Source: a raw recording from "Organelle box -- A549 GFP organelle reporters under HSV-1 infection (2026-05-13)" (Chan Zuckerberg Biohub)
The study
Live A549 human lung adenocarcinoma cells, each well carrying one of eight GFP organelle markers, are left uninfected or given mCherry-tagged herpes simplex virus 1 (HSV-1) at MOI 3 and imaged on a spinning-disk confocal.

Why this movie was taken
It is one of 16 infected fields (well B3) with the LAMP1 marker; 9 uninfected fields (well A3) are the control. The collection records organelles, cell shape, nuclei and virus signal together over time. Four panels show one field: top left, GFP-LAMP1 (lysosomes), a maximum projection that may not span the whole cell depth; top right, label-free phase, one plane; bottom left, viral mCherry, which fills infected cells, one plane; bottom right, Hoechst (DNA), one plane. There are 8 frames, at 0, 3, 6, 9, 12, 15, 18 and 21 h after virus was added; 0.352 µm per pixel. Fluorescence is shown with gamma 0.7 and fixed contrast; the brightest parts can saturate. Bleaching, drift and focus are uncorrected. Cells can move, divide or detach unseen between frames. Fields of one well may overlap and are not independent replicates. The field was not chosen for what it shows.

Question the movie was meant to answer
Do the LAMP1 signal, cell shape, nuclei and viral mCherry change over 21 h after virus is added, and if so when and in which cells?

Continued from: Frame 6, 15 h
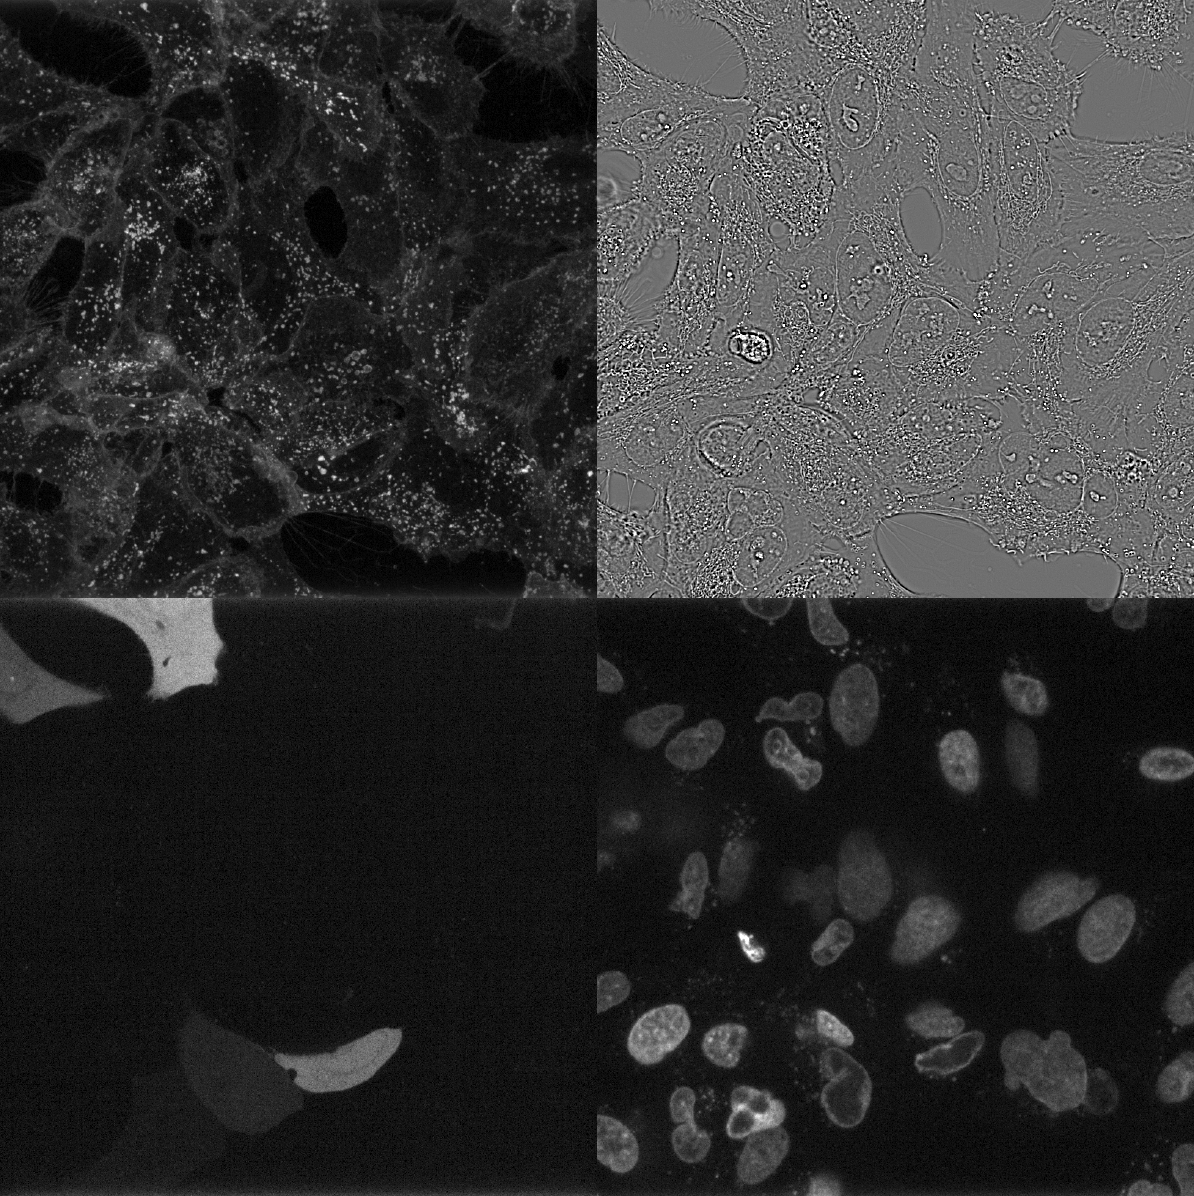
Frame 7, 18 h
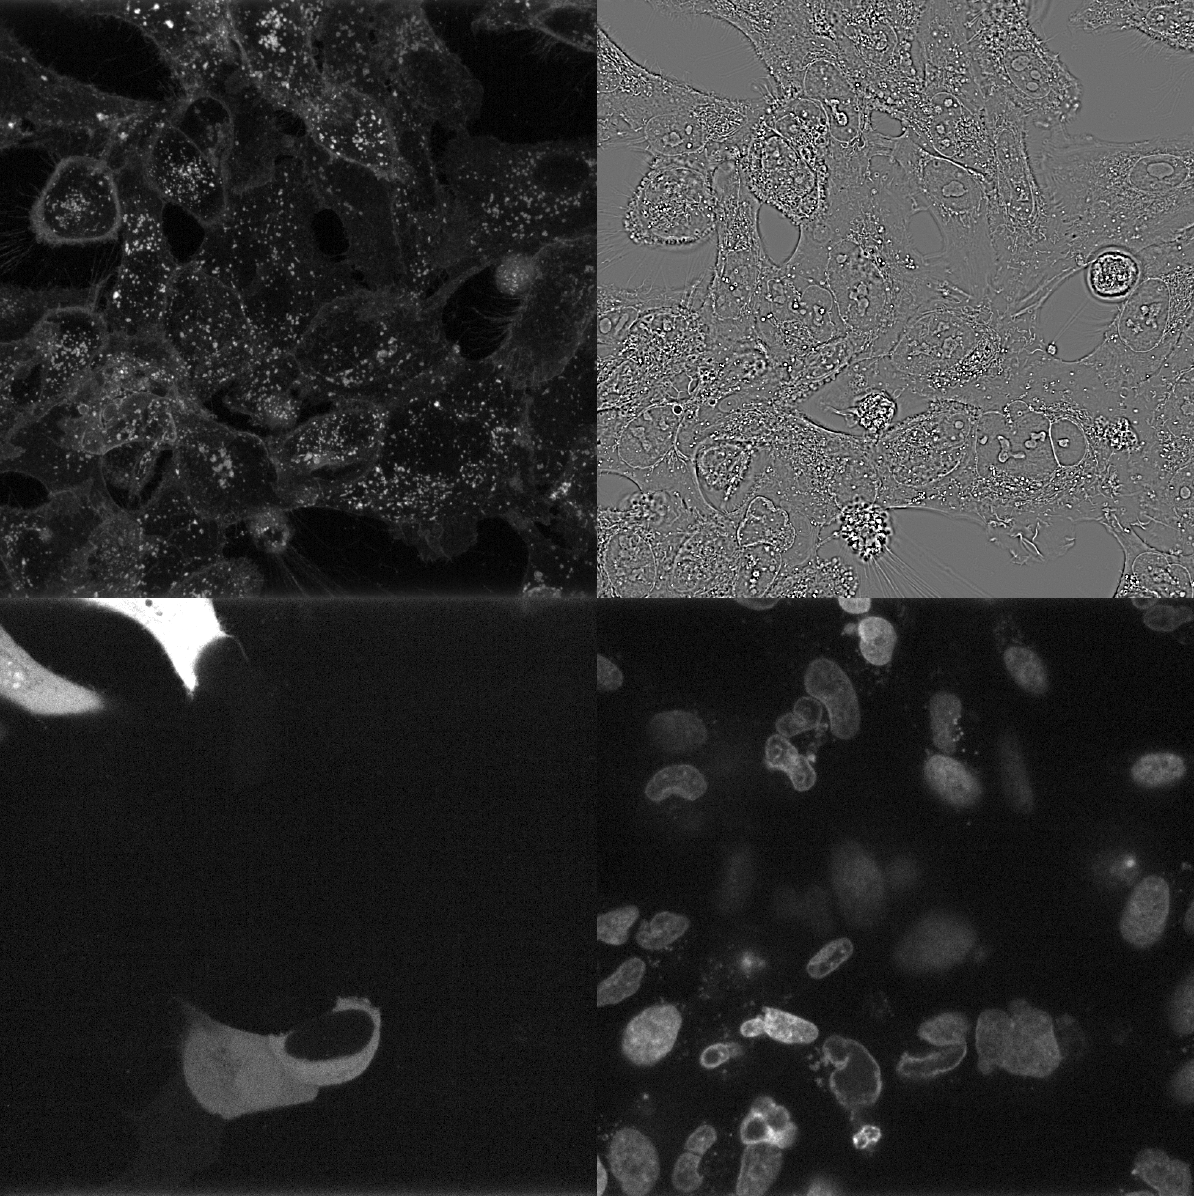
Viral expression is intensifying in some cells already switched on and reaching a new one. The top-edge cell now saturates mCherry and has drawn its margin into a taper with a trailing fibre, and the cell across the gap and the gap-side cell's neighbour have both brightened. The gap-side cell itself has levelled off, and the faint cell still lags. An elongated cell touching the top-edge cell is now dimly but clearly above background; spread by contact or late first-round expression could explain it.

The gap-side cell now wraps around an mCherry-negative, lysosome-rich area. A separate oval nucleus there and its own rim-stained nucleus bent into a crescent suggest that an uninfected neighbour has pushed into or over it, rather than a giant vacuole.

The brightening neighbour keeps its hollowed chromatin, and its lysosomes have gone from fine and scattered to coarse and grouped beside the nucleus. This could be infection-linked, but it is one cell, and juxtanuclear LAMP1 clusters also occur in uninfected wells.

Beside it, an mCherry-negative cell has rounded and blebbed, with bright DNA fragments and retraction fibres, probably apoptosis. Two other negative cells have rounded, but their nuclei are not sharp enough to tell mitosis from death. The 15 h compact DNA is now only a blurred spot, probably out of focus. Retraction has bared about 14% of the field.

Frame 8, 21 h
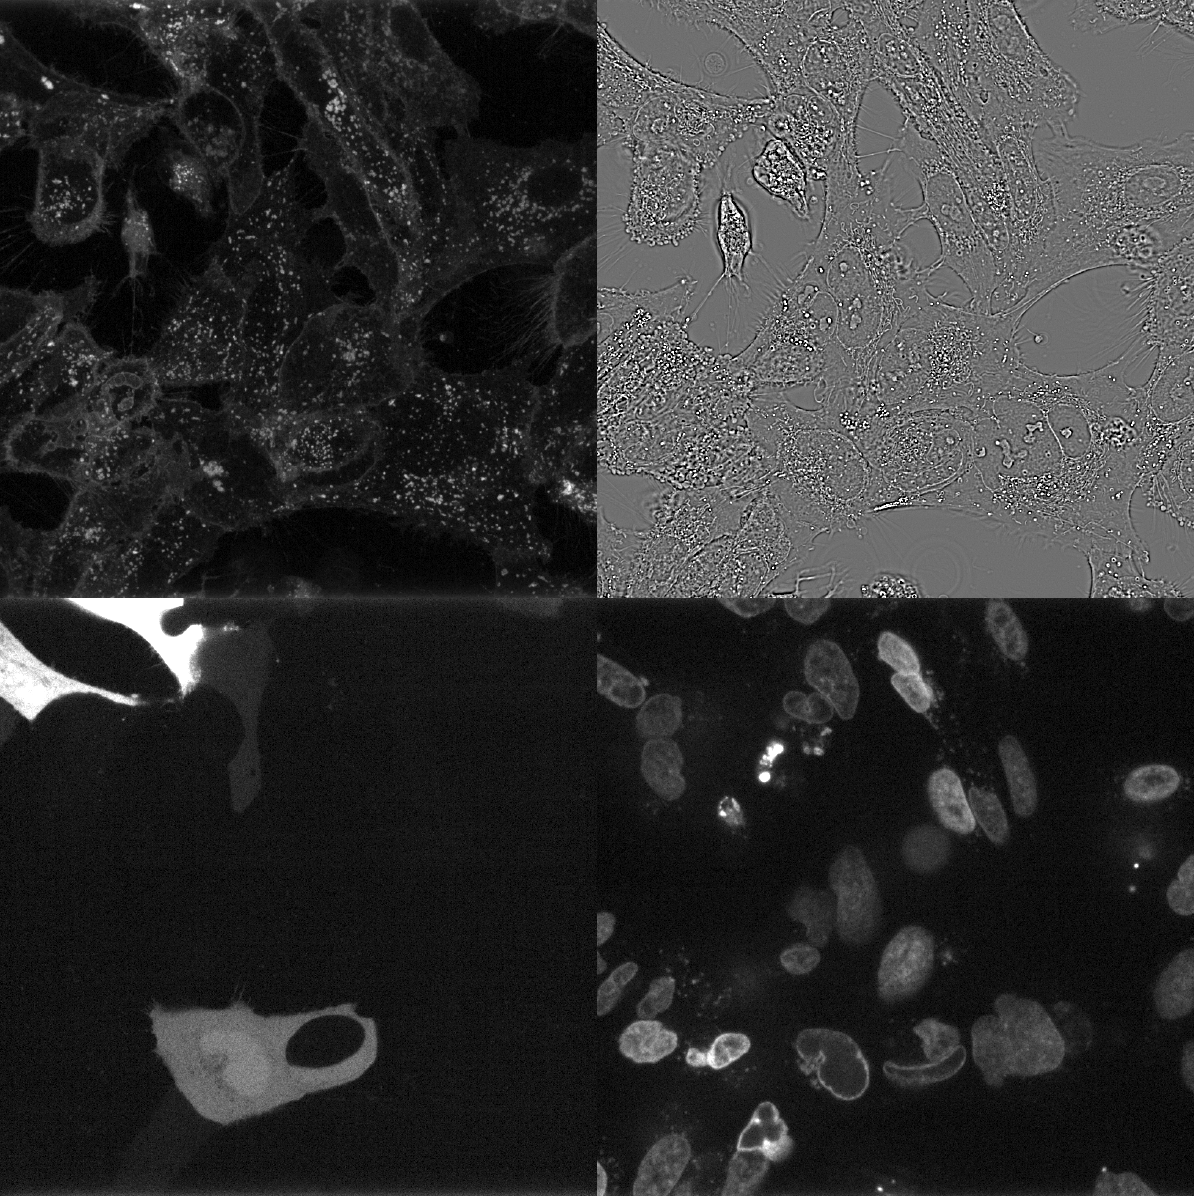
HSV-1 reporter expression keeps rising in several cells already switched on, including the newcomer. The top-edge cell remains saturated, while the cell across the gap brightens and stretches a thin process toward it. The elongated cell touching the top-edge cell, only dim at 18 h, is now plainly positive; contact suggests spread, but late first-round expression remains possible.

The gap-side cell stays level while its neighbour catches up, so they now match in mCherry with no step between them. The neighbour's reporter is strongest over its hollow, rimmed nucleus, so it probably accumulates there, although greater thickness could contribute. Its lysosomes have packed into a tight juxtanuclear cluster, still in this cell alone among the positives, and uninfected cells can look alike. The faint cell stays dim, with one hollowed nucleus and one ordinary one.

The sheet has loosened: bare area is about 22%, against about 3% at 3–6 h, and uninfected fields filled in over the same hours. Two mCherry-negative cells have shrunk into refractile spindles with bright, broken DNA, probably apoptosis, near where lobed nuclei lay at 18 h. Undetected infection cannot be excluded. The cells rounded at 18 h have left their places; one probably left a nearby vacuolated body with small DNA dots. By 21 h, infection marks a minority, while most mCherry-negative cells retain scattered lysosomes.

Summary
The A549 cells form a migrating epithelial sheet whose gaps open and close as cells spread and retract on LAMP1-labelled fibres. Through 9 h the two balance; from 12 h retraction wins, and bare area grows from about 3–4% to about 22% at 21 h. One cell was in metaphase at 3 h and had probably divided by 6 h. Lysosomes stayed mostly punctate. Viral mCherry was at background through 9 h, then appeared at 12 h in two clear cells and two faint ones, one a sliver at the field edge. By 15 h two more cells were positive and the first clear ones brighter. At 18 h one cell saturated and a dim newcomer appeared, plainly positive by 21 h, leaving infection visible in about seven cells, a minority. Some positive cells developed hollow nuclei with chromatin at the rim, fitting the known growth of HSV-1 replication compartments (PMC6832731). One such cell gathered its lysosomes beside its nucleus at 18–21 h. Several mCherry-negative cells rounded or shrank with broken DNA, probably dying. Staggered expression could reflect delayed first-round infection, spread, or both; HSV-1 onset is known to vary between cells by more than 3 h (PMC5671993).

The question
The movie answers partly. Viral mCherry clearly changes, from background at 0–9 h to asynchronous expression at 12–21 h. Nuclei change in some positive cells: a chromatin rim at 12 h in the gap-side cell and hollowing at 15 h in its neighbour. Rim-stained nuclei also appear in mCherry-positive cells of another infected field and were not seen in the two uninfected fields compared. Lobed nuclei precede mCherry, occur in uninfected wells and do not mark infection. LAMP1 clustering accompanies infection in only one cell (18–21 h) and resembles clusters in some uninfected cells, while overall LAMP1 dimming is shared with the controls, so a general lysosomal response is not shown. Cell shape changes most at the level of the sheet: it opens from 12 h here and in two other infected fields, while both uninfected fields filled in. Those controls began sparser and come from one other well, so the contrast suggests an effect of infection without proving it. Tapering and a long process appear in positive cells (18–21 h), but negative cells also retract, round and die. Three-hour sampling and edge cells limit attribution to single cells.

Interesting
1. The faint cell holds two touching nuclei from 12 to 21 h, one hollowed and one ordinary, and stays dim. Virus may be replicating in only one nucleus of a binucleate cell, or the holes may be indentations by vacuoles, or a second cell may overlap. The difference between the nuclei is clear, its cause uncertain. ICP8 staining and viral-DNA FISH would test it.

2. The gap-side cell and its neighbour differ sharply in mCherry at 15 h. The gap-side cell then levels off while the neighbour rises to match it, and by 21 h the step at their border is gone. They may have fused, or merely reached equal expression while touching; the neighbour must in any case make or receive much new reporter. The mCherry-negative space between them holds the nucleus that lay beside the gap-side cell since 12 h, so it is probably an overlapping or engulfed cell. Confidence in fusion is low. Confocal stacks with a membrane dye, and photobleaching one cell to see whether mCherry flows in, would distinguish these.

3. The sheet loosens, and mCherry-negative cells die at 15–21 h, although few cells make reporter. Undetected infection, signals from infected neighbours, abortive infection or background turnover could each contribute; fragmented DNA was present at 0 h, and broken DNA also appears in uninfected wells. Loosening is clear, death probable, and their link to virus unproven. Caspase-3/7 and ICP4 labelling, with gap area measured against density-matched uninfected wells, would test it.

